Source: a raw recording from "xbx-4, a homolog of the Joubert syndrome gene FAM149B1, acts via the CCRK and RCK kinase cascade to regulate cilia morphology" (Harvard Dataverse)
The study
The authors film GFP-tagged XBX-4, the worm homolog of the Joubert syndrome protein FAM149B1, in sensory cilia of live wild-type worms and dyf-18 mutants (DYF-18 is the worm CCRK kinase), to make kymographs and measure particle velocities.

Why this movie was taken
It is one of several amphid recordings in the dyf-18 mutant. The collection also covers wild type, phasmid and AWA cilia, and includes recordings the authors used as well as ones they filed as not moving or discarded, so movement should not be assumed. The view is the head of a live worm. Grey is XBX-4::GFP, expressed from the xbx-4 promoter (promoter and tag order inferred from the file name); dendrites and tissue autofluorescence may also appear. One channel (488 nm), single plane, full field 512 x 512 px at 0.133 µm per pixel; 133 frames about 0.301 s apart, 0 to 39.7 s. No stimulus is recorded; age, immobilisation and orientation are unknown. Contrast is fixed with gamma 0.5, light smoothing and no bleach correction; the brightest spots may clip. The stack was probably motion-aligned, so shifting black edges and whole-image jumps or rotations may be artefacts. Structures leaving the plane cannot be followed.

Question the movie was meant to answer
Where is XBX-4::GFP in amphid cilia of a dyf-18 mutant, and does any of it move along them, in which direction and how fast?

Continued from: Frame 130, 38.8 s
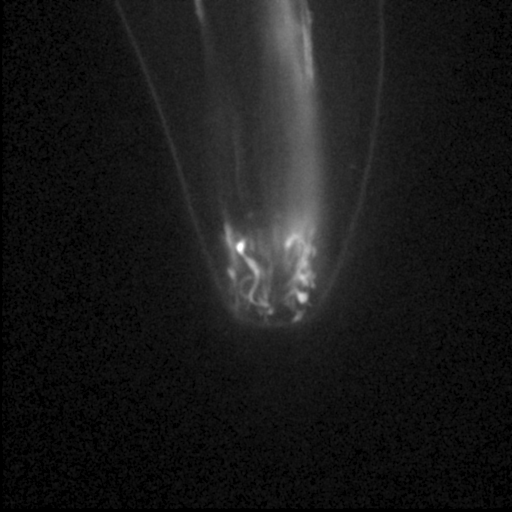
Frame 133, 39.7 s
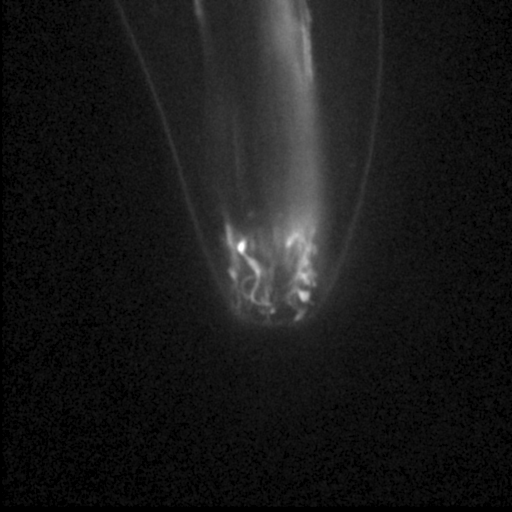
The head completes its return and settles, with XBX-4 still in the ciliary pools it occupied at the start. The clump nearest the nose moves back about 0.3 µm, mostly by 39.1 s, and becomes more wedge-shaped as the head turns its last 0.4 degrees. The swelling shifts only about 0.1 µm, while the kinked process and its looped branch persist. The body-wall speck fades, so a slight focal change probably adds to this. A wild-type anterograde train would have advanced only about 0.6 to 1.2 µm here, and none can be followed.

Across nearly 40 s, XBX-4 is clearly present in the ciliary region without DYF-18, and its visible bulk does not travel. After allowing for head rotation, signal along the kinked process and the opposite clumps stays in fixed bands with no slanted track, so no direction or IFT speed can be assigned. A train adding about a fifth to the local brightness of the kinked process should have shown; fainter trains, anchoring and balanced exchange remain possible, and photobleaching would help separate them. Total signal falls by only about 8%. Whether losing DYF-18 causes this behaviour remains open, because wild-type recordings examined in the same way do not give a clear moving train either.

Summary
Amphid sensory neurons send dendrites to the nose, where their cilia sample chemicals. Cilia make no protein, so XBX-4 must be brought in; other work shows that kinesin-2 carries IFT cargo to the tip and dynein returns it. Without DYF-18, XBX-4::GFP is still concentrated in the last 13 µm or so before the nose tip. From 0 to 39.7 s it stays in the same structures: a bright swelling, probably a ciliary base or local pile-up, the kinked process and curved branch beside it, and the opposite hook and clumps. This bulk pool is probably anchored, or exchanges without changing shape. Total signal falls only about 8%, mostly attributable to bleaching.

What moves is mainly the head, which swings sideways over a range of nearly 5 degrees, notably around 0 to 3, 6 to 12, 22.9, 26.5, 30 to 32 and 37.9 s. The opposite clump shifts by up to 0.9 µm with these swings while the swelling hardly moves, because it lies near the centre of rotation in the aligned recording. Around 12.9 s the nose tissue also deforms locally with little swing. Thin branches fade and return within 0.3 s, which fits motion blur, tilt or focus rather than transport or regrowth.

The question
The movie answers this partly. Location is fairly clear: XBX-4 occupies the ciliary region on both sides of the nose, as the frames at 0.0, 22.3 and 39.7 s show, although base, axoneme and individual cilium type cannot be assigned without markers. For movement, no particle can be followed in either direction, so no speed can be given. The best tests are the quiet stretches from about 15.7 to 19.9 s and 32.5 to 35.5 s, when structures hold within 0.2 µm and a wild-type anterograde train, at about 0.8 to 1.3 µm/s [PMC3112216], would have covered roughly 3 to 5 and 2 to 4 µm. After correction for head rotation, the kinked process shows only static bands. This rules out visible bulk travel and trains brighter than about a fifth of the local signal there, but not fainter ones or trains in the crowded opposite group. It cannot show what DYF-18 loss changed: two wild-type recordings examined in the same way, in other orientations, gave no clear moving train either.

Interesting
First, XBX-4 stays concentrated in one swelling at the start of the kinked process. It could be an enlarged ciliary base or stalled cargo. I am confident that it persists, but unsure of its identity. A transition-zone marker, an IFT marker and photobleaching recovery would separate these, with wild type as control.

Second, the kinked process, nearly 11 µm long as drawn from the swelling to its far end, and its curved branch keep their bends for 40 s. Loss of DYF-18 is known to lengthen cilia [PMC9391949], so they may be overlong, misshapen cilia packed into a small space, or normal cilia that overlap. My confidence is moderate to low. Single-neuron labelling, z-stacks and electron microscopy in both genotypes would tell.

Third, the head keeps swinging between a few similar positions: 0.3 resembles 30.4 s, and 3.6 resembles 28.0 and 38.8 s. The repeated swings are well supported, but their cause is not recorded; head-muscle activity is a guess. The apparent steadiness of the swelling cannot be taken as firmer proximal attachment, since alignment could produce it. Unaligned imaging with muscle calcium, with and without a paralytic, would test this.

